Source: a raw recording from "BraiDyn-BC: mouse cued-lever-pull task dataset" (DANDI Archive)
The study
25 water-restricted, head-fixed mice were imaged over 15 sessions while learning to pull a lever with the right forelimb within 1 s of a tone and hold it for water. The collection was made to relate cortex-wide activity to movement and to behavioural change during learning.

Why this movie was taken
It is a one-minute excerpt, not chosen for its content, from training day 9 of one awake female (VG1-GC#127, VGluT1-Cre::Ai162, 203 days old). GCaMP6s in excitatory neurons reports population calcium, not single cells, through the intact skull. Left panel: blue-excited fluorescence, fixed contrast. Right panel: blue minus violet dF/F against each pixel's 25th percentile in the clip, black -7.6% to white +30.5%; some blood-flow signal remains on vessels. Olfactory bulbs top, visual cortex bottom, left hemisphere left. The clip runs 0 to 59.4 s in 199 frames, each averaging 9 raw frames (about 0.3 s), so faster changes are blurred. Scale not recorded. One 0.2 s tone at 3.9 s was followed by a successful pull, with water at 4.5 s. The lever was pulled at 4.5-12.3 s, then in many short bouts without a recorded tone until the end; lick contacts largely accompany pulls.

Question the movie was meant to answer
How, if at all, does activity across the dorsal cortex change around the tone, water, lever pulls, licking and body movement, and where?

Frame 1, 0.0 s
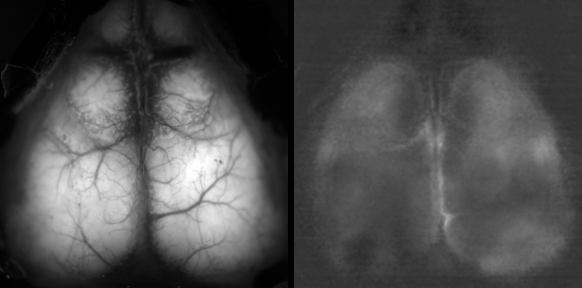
The excitatory neurons of the dorsal cortex are in a moderate, patchy state of ongoing activity, before the tone. Both hemispheres are seen through the intact skull, from the olfactory bulbs back to visual cortex, with the superior sagittal sinus and its tributary veins absorbing light along and beside the midline. GCaMP6s in VGluT1 neurons brightens as spiking and synaptic input raise calcium; each spot pools many cells and their neuropil, and the indicator's slow decay outlasts the spikes. After nine training days, the tone should engage auditory and premotor circuits, the pull the left forelimb motor and somatosensory cortex (opposite the working limb), and licking the orofacial areas on both sides, while movement and arousal often recruit much of the cortex.

Here dF/F is mildly raised over frontolateral cortex on both sides, with stronger lateral patches, probably face or mouth somatosensory cortex, and over right posterior, probably visual, cortex. Medial frontal and much of left posterior cortex sit nearer baseline. This could reflect small face movements or spontaneous activity; the frame cannot say which. The brightest lines follow the sinus and veins, so they report residual blood-volume or oxygenation change rather than neuronal firing.

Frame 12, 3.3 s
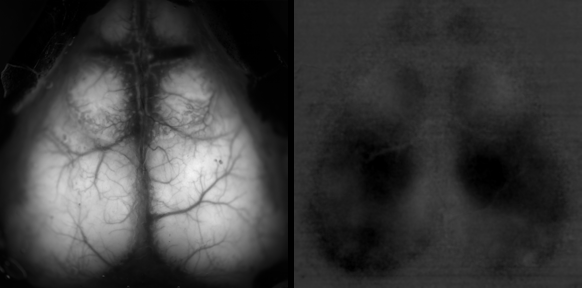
The excitatory populations of the dorsal cortex settle into a quieter state before the tone, most strongly in matching central parietal patches of both hemispheres, probably limb and trunk somatosensory cortex. dF/F there falls below each site's reference level by about 1.2 s and reaches the display floor by 2.7 s; at 3.3 s the patches are still about 7-8% below reference, while frontal and lateral cortex have begun to recover. Left visual cortex falls too, and the right posterior activity seen at the start fades. The decline is not uniform: frontal motor and lateral, probably face or whisker, areas rise briefly on both sides around 1.8-2.1 s while the parietal patches stay low.

The mirror symmetry suggests shared thalamic, callosal or neuromodulatory drive. Reduced sensory feedback is a plausible reason: no pull or lick contact is recorded yet, and the load sensor averages only half its session mean. Blood absorption is a smaller concern, because the blue-excited signal itself drops by about 5% there. The earlier midline vessel signal lost most of its strength within 0.3 s, so a quick mechanical change in the sinus now seems likelier than a slow blood-volume change.

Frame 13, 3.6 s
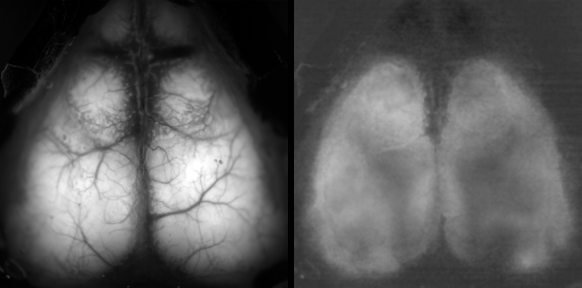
Excitatory neurons across both hemispheres are now activated almost together, ending the quiet phase within one 0.3 s frame. dF/F climbs from around or below reference to roughly 10-18% over much of frontal, lateral and posterior cortex. It is strongest in left frontal motor cortex, with further peaks in left lateral cortex, paired strips beside the midline (probably retrosplenial) and a spot in right posterolateral, probably visual, cortex. The parietal patches remain lowest, partly because they started lowest.

The olfactory bulbs do not brighten, and the implied violet signal over cortex changes by only about 1%, so neither a general illumination change nor blood flow explains the rise. Such breadth suggests shared drive, perhaps an arousal surge or a spontaneous cortical wave, rather than a private forelimb command. Body movement is recorded as low around now and no lick or pull has begun, so a vigorous movement is less likely than a small twitch. The stronger left frontal signal could include preparation for the right-limb pull. By the recorded times this rise precedes the tone at 3.9 s, and none of eight other tones given to this mouse on days 1 and 8 is preceded by a comparable rise, so it is probably not a tone response unless timing is off by about a frame.

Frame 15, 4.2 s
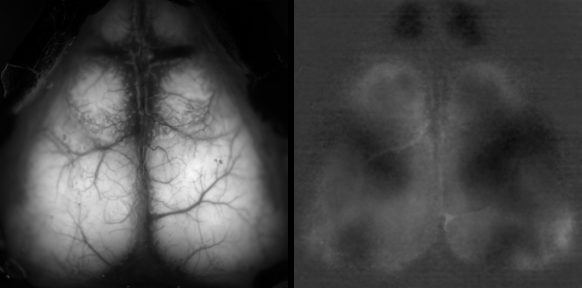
The excitatory populations hold their broad activation for one more frame, then fall almost everywhere within 0.3 s, just before the pull at 4.5 s. At 3.9 s posterior cortex strengthens, especially on the left and in the right posterolateral spot. By 4.2 s most cortex is within a few percent of reference, and the central parietal patches on both sides drop below it, much like the earlier quiet state. Anterior frontal cortex stays slightly raised, so no selective left forelimb command stands out.

Loss of shared drive, perhaps with inhibition, is the likeliest cause, although the fall is fast for GCaMP6s. The blue-excited fluorescence itself drops by 9-12% while the implied violet signal stays nearly flat, so blood absorption and the correction contribute little. The olfactory bulbs darken by a few percent too, so reduced drive may not be confined to cortex.

The right posterior focus now lies further lateral, where a spot first appeared at 3.9 s, and it holds near 8% while its left partner falls. That could be a tone response in auditory or neighbouring cortex, but it is one-sided, began with the pre-tone rise, and has no consistent counterpart at other tones given to this mouse.

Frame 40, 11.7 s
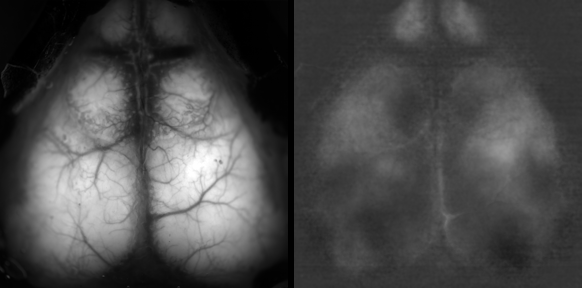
The excitatory populations enter a second, sustained activation during the pull and water period, which then contracts into sensorimotor areas. By 5.4 s dF/F is raised over most of both hemispheres, most strongly in right visual cortex (about 17%), while medial frontal patches and paired lateral patches, probably whisker cortex, stay lower. Body movement is recorded at nearly twice its session average at 4-6 s, with the lever held and lick contacts from 4.4 s, so combined movement, licking, reward and arousal probably provide the shared drive. The right visual excess has no clear cause in the task and has largely gone by 6.6 s, falling below reference by about 8 s.

Central parietal and lateral spots, probably limb and mouth somatosensory cortex, outlast it on both sides, fitting feedback from holding and licking. After a lull at 10.5 s, frontolateral and somatosensory cortex rise again, strongest on the right, so this is no selective left forelimb signal.

The sinus and veins light up within a frame of the first lick and pull, then jump up and down from frame to frame before fading at 8-11 s and flashing again. That is too fast for slow blood flow and suggests that movement displaces or squeezes the sinus. The olfactory bulbs rise gradually from below reference to about 8-10% by 10-11 s, perhaps with sniffing.

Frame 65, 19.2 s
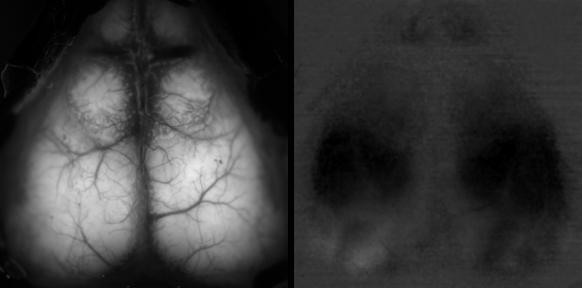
After the long pull ends at 12.3 s, the excitatory populations shift their activity between sensorimotor and visual cortex, then fall into another deep quiet state. Limb somatosensory cortex peaks on both sides at about 13.2 s, as the lever is pulled again at 13.3-13.9 s, within broad activation. By 14.1 s visual cortex is strongest, and by 15.6 s it is almost alone, mainly on the left. Sensorimotor cortex is active again at 16.2-17.1 s, with and just after a recorded pull and lick bout (15.9-16.7 s), and by 18.0 s only posterolateral foci remain.

At 19.2 s, paired parietal and lateral areas, probably limb, whisker and mouth somatosensory cortex, lie well below reference. The blue-excited fluorescence dims there too, so the violet correction alone is not the cause. The fall comes in the gap after that bout, so lost limb and mouth feedback is a good explanation, as before the tone. Posterior activity without matching sensorimotor activity probably reflects internal or visual drive.

The sinus brightens only at 13.2-13.5 and 15.9-16.8 s, in step with the two recorded bouts, so it marks movement rather than slow blood flow. The olfactory bulbs dip during the second bout and peak about 1 s after it.

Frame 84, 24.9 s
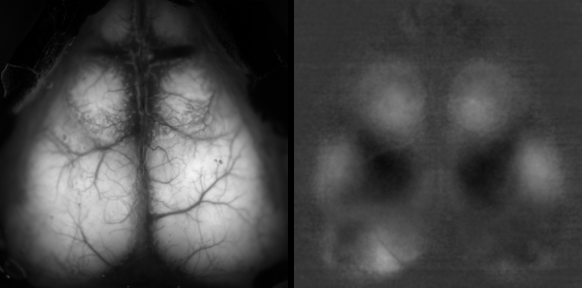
The excitatory populations recover from the deep quiet state with the next movement bout, split into opposing sensorimotor groups, then quieten and split again. Lick contacts run from 19.4 to 22.4 s with short pulls at 19.4, 20.5 and 21.7 s. Frontolateral cortex leads at 20.1 s while medial frontal and lateral parietal areas lag, and by 21.0 s activity is broad, strongest in right visual cortex. At 21.6 s medial frontal motor and lateral, probably whisker, cortex jump together on both sides from near reference to about 20-25%, while limb cortex stays near 2%. They have halved by 22.2 s and reach reference by 23.1 s; at 24.0 s, after licking has stopped, most sensorimotor cortex is below reference. The same pair returns at 24.9 s, near 10%, while central parietal, probably limb, cortex stays about 5% below.

Whisker motor cortex is densely innervated by whisker somatosensory cortex, and its deep neurons fire before whisking starts (PMC5196025), so whisking or other face movement with little limb feedback could explain this pairing; whisking itself was not recorded. It also shows that quieting need not be shared across somatosensory cortex. A left visual focus persists through the second lull, so it is probably driven separately.

The sinus flashes at 19.5-20.4 and again at 21.9 s follow the recorded pulls and licks, pointing to movement rather than slow blood flow.

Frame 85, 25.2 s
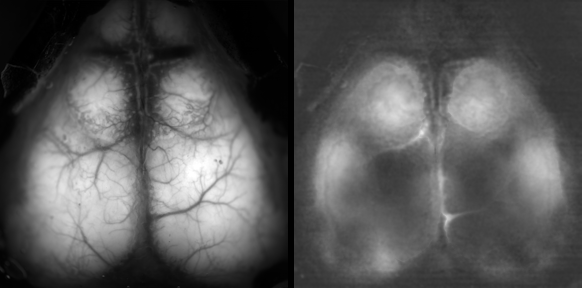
The excitatory populations of the frontal motor and lateral, probably whisker or face, areas surge on both sides within one 0.3 s frame, just as a lick bout (25.1 s) and pull (25.3 s) begin. Their dF/F roughly doubles to 15-23%, and the lateral patches spread along the hemisphere margins. Central parietal, probably limb, cortex rises too, from about 5% below reference to slightly above it, yet stays the lowest sensorimotor region. The pairing seen at 24.9 s, before the first recorded contact, therefore survives on top of a broad increase, rather than limb cortex joining as an equal partner. The left visual focus barely changes, supporting separate drive and arguing against a purely uniform optical shift.

Preparation and start of the bout, with licking, whisking or arousal, could supply this combined local and shared drive. Most of the cortical rise is probably neuronal: the implied violet signal over frontal and lateral cortex changes by only 1-2%, and the image does not measurably shift. The sinus and its tributary veins are different. They flash on at both wavelengths, as expected if movement displaces or squeezes them.

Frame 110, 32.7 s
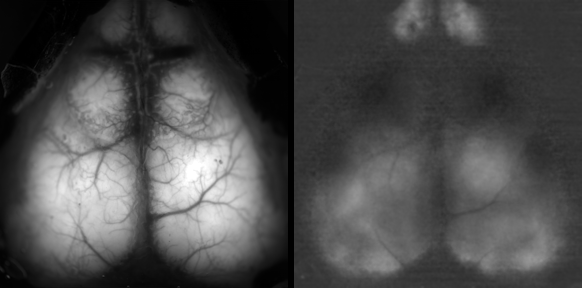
The excitatory populations reverse their earlier pairing: central parietal, probably limb and trunk, cortex becomes active together with visual cortex, while frontal motor areas go quiet. The surge has collapsed by 26.4 s, leaving a parietal focus that is strongest on the right. After a lull at about 27.3 s, parietal cortex rises on both sides to 11-16% by 28.8 s and visual cortex joins by 29.7-30.3 s. Parietal cortex peaks near 15-16% at 31.5 s, and both remain near 9-12% at 32.7 s, with frontal cortex at or slightly below reference.

The records explain much of this. The lever is pulled repeatedly (28.0-32.1 s) and body movement runs at nearly twice the session average, while lick contacts stop at 28.8 s apart from 31.3-31.7 s. Limb and postural feedback with little licking would therefore drive parietal cortex and spare the face areas. The signal is bilateral, so it does not look like a selective right-limb command.

The sinus and veins flash at 28.5-28.8 and 31.5 s, when pulls come with licks, but stay dark from 29.1 to 30.9 s although the lever is still being pulled. The cortical pattern persists throughout, so it is largely separate from that signal. The olfactory bulbs brighten gradually, perhaps through sniffing-driven activity.

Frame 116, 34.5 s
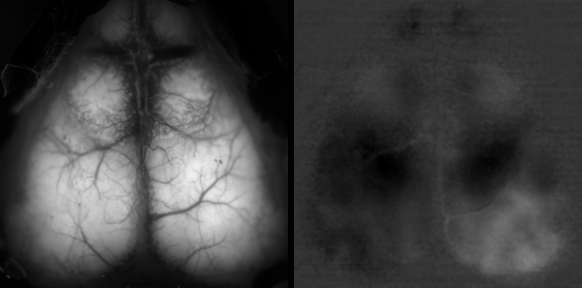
The excitatory populations of both parietal areas, probably limb and trunk cortex, withdraw together while the two visual cortices part company. Parietal dF/F drops from about 8-10% to near reference by 33.6 s, then sinks to about 6-7% below it by 34.5 s, a decline slow enough for GCaMP6s clearance after firing falls. Loss of limb or postural feedback could explain this, as in earlier lulls, with frontal motor areas edging slightly above reference.

Left visual cortex falls below reference by 33.9 s, whereas the right stays active and by 34.5 s spreads forward and laterally, perhaps into higher visual areas. The visual-parietal grouping I described therefore reflected overlap rather than one linked state. One-sided drive, perhaps from the left visual field or internal activity, is possible; a global optical or blood change would hardly spare one hemisphere. A right lateral, probably whisker or mouth, focus flares at 33.6 s and is gone by 34.2 s. The olfactory bulbs fade alongside the parietal decline.

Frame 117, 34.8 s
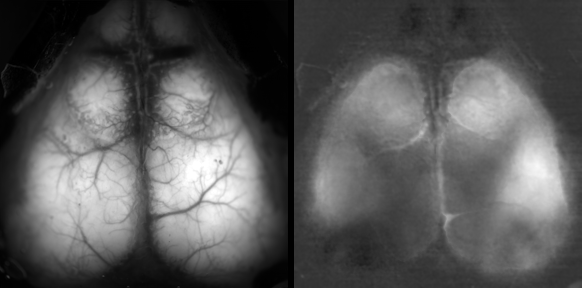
The excitatory populations of frontal motor and lateral, probably whisker or face, cortex activate together on both sides within one 0.3 s frame, reviving the pairing seen at 24.9-25.2 s. Frontal dF/F climbs from about reference to roughly 16% on the left and 22% on the right. Right lateral cortex goes from about reference to 25% or more, well above its left counterpart near 14%. Parietal, probably limb, cortex recovers from below reference to only about 4-8%, so it again lags.

The surge comes in the frame that leads into a recorded lick bout (35.0 s) and pull (35.2 s), so it probably belongs to the start of that bout: a whisk, lick or other face movement with arousal. Stronger left-sided facial input could explain the right bias, but whisking was not recorded. The larger right response again gives no sign of a selective right-forelimb command.

Right visual cortex, already active, holds at about 7% without joining the surge, while left visual cortex stays slightly below reference, supporting separate control. The sinus and vein borders begin to flash, but the implied violet signal over the surging areas changes by 1% or less and the image does not measurably shift, so motion is not what produces this regional pattern.

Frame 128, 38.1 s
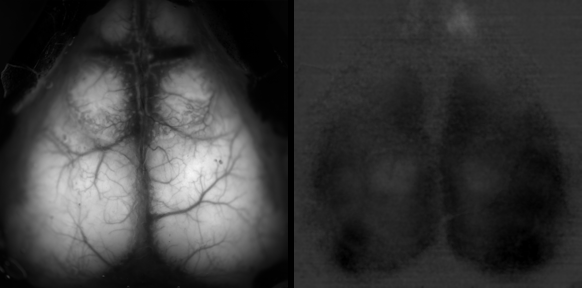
The excitatory populations pass the frontal and face-area surge to limb and visual cortex, then fall into another cortex-wide quiet state. The surge peaks at 35.1 s as licking starts, and by 35.4 s activity is broad but weaker. At 36.0-36.6 s the lateral, probably whisker, patches sink while paired parietal, probably limb, foci and both visual cortices rise, along with a right anterolateral, perhaps mouth, spot. Visual cortex stands out on both sides at 36.9 s, so the earlier left-right split was temporary. The lever is pulled from 35.2 to 36.7 s with licks until 36.3 s, so a face-led start followed by limb and mouth feedback and arousal fits this order.

Cortex then drops within about 1.2 s, once the bout is over. The parietal foci fade last, and visual cortex goes from roughly 10% above reference to the lowest level, about 4-7% below. Lost shared drive probably causes this; the blue-excited signal falls as well. The olfactory bulbs brighten as cortex quietens, peaking about 0.8 s after the pull ends, so a global optical change is unlikely; resumed sniffing is possible. The sinus stays bright for nearly the whole bout and darkens with its end, so this longer flash follows movement and is not evidence of a slow blood response.

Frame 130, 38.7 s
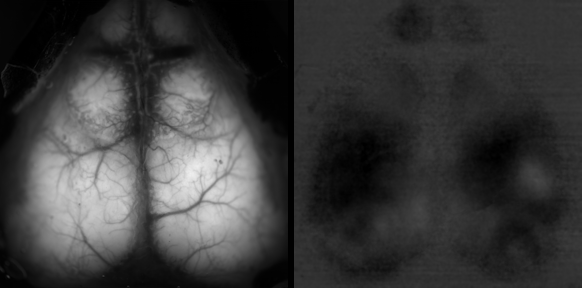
The excitatory populations carry the quiet state from visual into sensorimotor cortex, so the low point moves forward rather than lifting everywhere. The paired parietal foci, probably limb cortex, fade at 38.4 s. By 38.7 s they and the neighbouring anterolateral areas lie about 5-7% below reference on both sides, which fits continued loss of limb and face feedback, since no pull or lick is recorded now, with GCaMP6s clearing after firing falls. Medial frontal and most of visual cortex meanwhile recover toward reference, and left medial posterior cortex edges just above it. The opposite directions argue against a single optical or blood change.

A right lateral focus, probably posterior whisker or adjoining auditory cortex, appears by 38.4 s and persists a few percent above reference, with no left partner. Left whisker contact or a spontaneous local event could drive it. A tiny right visual spot also emerges.

The olfactory bulbs, already fading, drop a further 4-5% to slightly below reference. The fall is in the blue-excited signal and the image does not measurably shift, so a pause in sniff-linked activity seems likelier than blood or motion.

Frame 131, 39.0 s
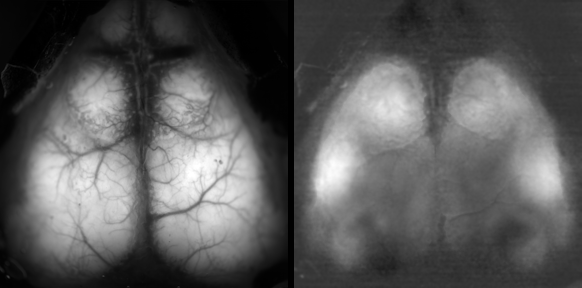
The excitatory populations of frontal motor and lateral, probably whisker or face, cortex fire up together on both sides, ending the quiet state within one 0.3 s frame. Lateral dF/F jumps from below reference on the left, and just above it on the right, to about 20-28%; frontal areas reach about 25% on the left and 19% on the right. Parietal, probably limb, cortex rises only to about 6-9%, and medial visual cortex stays near reference, so this is another strong instance of the face-like pairing.

The right lateral focus of the last frames lies within the new patch and now has a left partner, so whisker cortex seems likelier than auditory. The surge falls in the frame that leads into the next recorded lick (39.2 s) and pull (39.4 s), as the 34.8 s surge did, so a whisk or face movement that opens the bout, with arousal, is a good candidate. The slight left frontal bias could include right-forelimb output, but the previous surge leaned right, which makes that weak evidence.

The sinus has not yet flashed, the olfactory bulbs stay dark, the implied violet signal changes by less than 1% and the image does not shift, all of which strengthen a neuronal reading. The faint glow outside the brain is probably scattered light.

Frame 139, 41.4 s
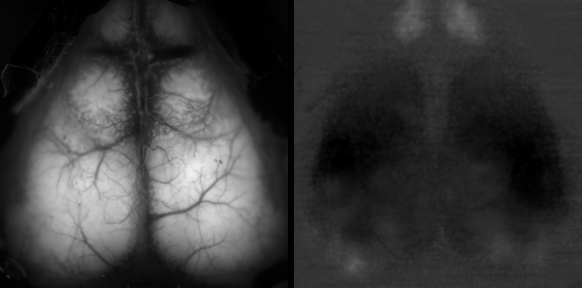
The excitatory populations repeat the sequence of the previous surge: frontal and lateral face-like areas fire first, limb and visual cortex outlast them, then sensorimotor cortex goes quiet. The lateral, probably whisker, patches have fallen to a third or less of their peak by 39.6 s and lie just below reference by 40.2 s, while paired parietal, probably limb, patches and posterior visual cortex stay a few percent above it until 40.5 s. Licks are recorded at 39.2-40.1 s and a pull at 39.4-40.3 s, so a face-led start followed by limb feedback and arousal fits this order.

By 41.4 s, a second after the bout, the lateral patches, the most active at 39.0 s, are lowest, near the display floor of -7.6%. Lost sensory drive, perhaps with inhibition, could explain this. The blue-excited signal falls just as far while the implied violet signal barely moves, so added blood absorption is not needed. Visual cortex is less depressed, with a small left focus remaining. The olfactory bulbs brighten again as cortex quietens, peaking about 0.8 s after the bout, perhaps through sniffing.

The sinus lights up at 39.3 s and is dark by 40.5 s, tracking the recorded bout rather than the surge, so the two signals have different sources.

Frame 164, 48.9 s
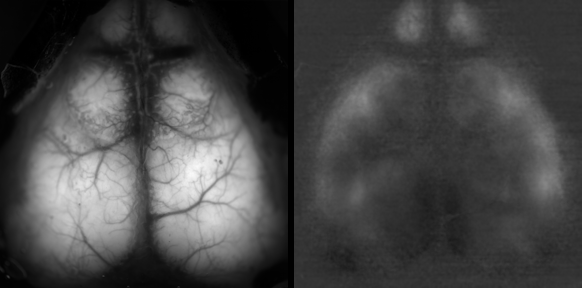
The excitatory populations leave the quiet state by alternating between whisker-like and limb-dominated patterns, then retreat to the lateral margins. At 42.6 s, before any recorded contact, frontal motor and lateral, probably whisker, cortex rise weakly on both sides while parietal, probably limb, patches stay about 2-5% below reference. By 43.8 s, within the bout of 43.2-44.4 s, frontolateral and visual cortex lead, and the whisker patches lag. Limb cortex peaks near 8-11% at 44.1-44.4 s, is deeply depressed at 46.2-46.5 s and is active again at 47.7 s, following the next bout (46.6-47.4 s). Limb feedback coming and going with the recorded pulls explains this well.

At 48.6-48.9 s activity near 10% lines the anterolateral edges of both hemispheres, probably mouth and face cortex, with lateral foci behind. No lick contact is recorded between 47.3 and 50.3 s, so licking at the spout is not the cause; grooming, chewing or other face movement might be. Limb cortex has faded, and midline posterior and left visual cortex lie near or slightly below reference, ending the left visual focus.

The olfactory bulbs brighten at 45.0 and 48.9 s, roughly 0.6 and 1.5 s after the two bouts end, so their rise follows the end of movement more closely than it follows cortical quiet. The sinus flashes fall within the bouts.

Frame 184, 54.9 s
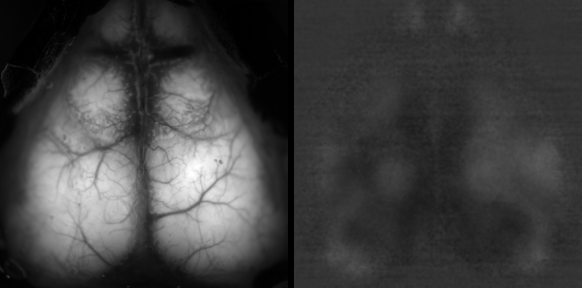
The excitatory populations swing through two more cycles of quiet and activity, and the quiet moves from sensorimotor to visual cortex. At 49.8 s, more than 2 s after the last bout, limb and face areas lie about 4-6% below reference on both sides while visual cortex stays slightly above it. By 51.0 s, during a recorded pull and lick bout (50.3-51.8 s), activity is broad and strongest in sensorimotor cortex. Limb and lateral patches remain near 8-11% at 51.9 s, after the sinus flash has gone, so they do not share its source. Renewed limb and face feedback fits.

At 52.8 s, with no bout recorded, both visual cortices fall to about the floor and parietal, probably limb, cortex is also low, yet lateral, probably whisker, patches and small medial frontal spots stay raised. Lost limb feedback cannot easily explain the visual dip; reduced visual or arousal drive or inhibition might. The blue-excited signal falls even further than the corrected one, so the correction does not create it. Visual and frontal cortex rebound by 54.0 s with the next bout (53.5-54.2 s) and its sinus flash. By 54.9 s only weak parietal foci, larger on the right, and posterolateral rims remain, again with no selective left forelimb signal.

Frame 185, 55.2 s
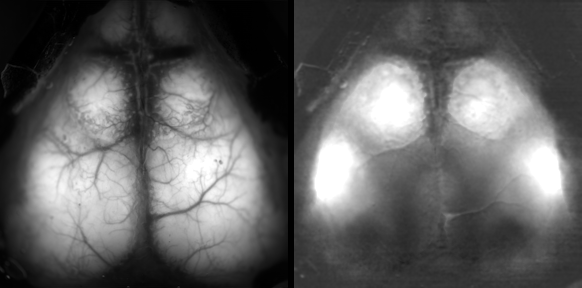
The excitatory populations of frontal motor and lateral, probably whisker or face, cortex fire together on both sides within one 0.3 s frame, the strongest instance of this pairing. Both areas start near reference, apart from a weak right lateral focus. Both lateral patches and the left frontal core now exceed the +30.5% display limit, so their peaks cannot be compared. The left frontal fluorescence also brightens by about 36% before correction.

A pull starts at this moment (55.2 s) within a lick bout that began at 53.5 s, so the surge again marks the start of a movement. A whisk or other face movement with arousal could drive it, though whisking was not recorded. Parietal, probably limb, cortex rises by about 9% and visual cortex stays near reference, so the drive is regional. The saturated frontal area is larger on the left, as at 39.0 s, so right-forelimb output could contribute, but the strong right-sided activity prevents a selective reading.

The sinus stays mostly dark and the olfactory bulbs brighten slightly. The image does not measurably shift, so the faint glow beyond the brain is probably light scattered from the surge rather than motion.

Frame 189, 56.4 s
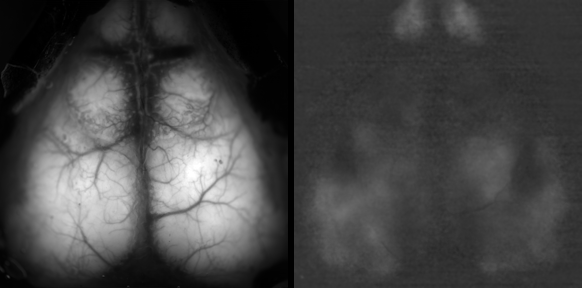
The excitatory populations of the frontal and whisker- or face-like areas fall silent together, and a weak parietal and posterior pattern outlasts them. Frontal dF/F drops from near or above the display limit to about 10% by 55.8 s and to around reference by 56.4 s. The lateral patches lag slightly and end near reference at their inner edges. Reduced firing with GCaMP6s clearance probably sets this decline. The implied violet signal dips by 2-3% at 55.8-56.1 s, as blood flowing into newly active cortex would do, but that is far smaller than the fall.

Parietal, probably limb, cortex drops from its surge level of 10-12% to about 4-7% and then holds, mainly on the right, and posterolateral areas on both sides stay about 4-5% above reference. Licks stop at 55.6 s while the lever stays pulled until 56.4 s, so limb feedback outlasting face movement fits, as after 39.0 s but more weakly.

The sinus flashes at 55.5 s, one frame after the surge, and fades as licking stops although the pull continues. The olfactory bulbs, slightly raised during the surge, dip at 55.8 s and brighten again to about 5-6% by 56.4 s, perhaps through sniffing.

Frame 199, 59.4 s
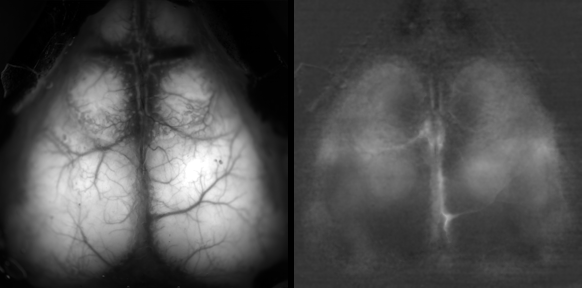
The excitatory populations of sensorimotor cortex fall into a deep quiet state, then recover from the frontal margins back into limb cortex. The pull ends at 56.4 s, and parietal, probably limb, patches sink by 57.0 s while lateral, probably whisker, spots stay raised. By 57.9 s the spots have joined them at or near the display floor on both sides, so the true depth is unknown. Midline and most visual cortex stay near reference, so sensorimotor drive was probably lost selectively; the blue-excited signal itself is 5-7% down, with the violet correction adding about 1-2% in limb cortex.

Anterolateral frontal cortex, probably mouth and face areas, leads the recovery at 58.5 s, as licking and a pull begin at 58.4 s. Activity spreads laterally by 58.8 s, reaches both limb patches by 58.8-59.1 s and stands at roughly 10-12% there by 59.4 s, with visual cortex still near reference. Mouth and face activity followed by limb feedback from the held lever fits this order.

The sinus brightens from 58.5 s, peaks at 59.1 s and dims at 59.4 s, after licking ends, while limb cortex stays high, so limb activity is not simply the sinus signal. The clip ends without a selective left forelimb response, and one tone cannot separate task from spontaneous activity.

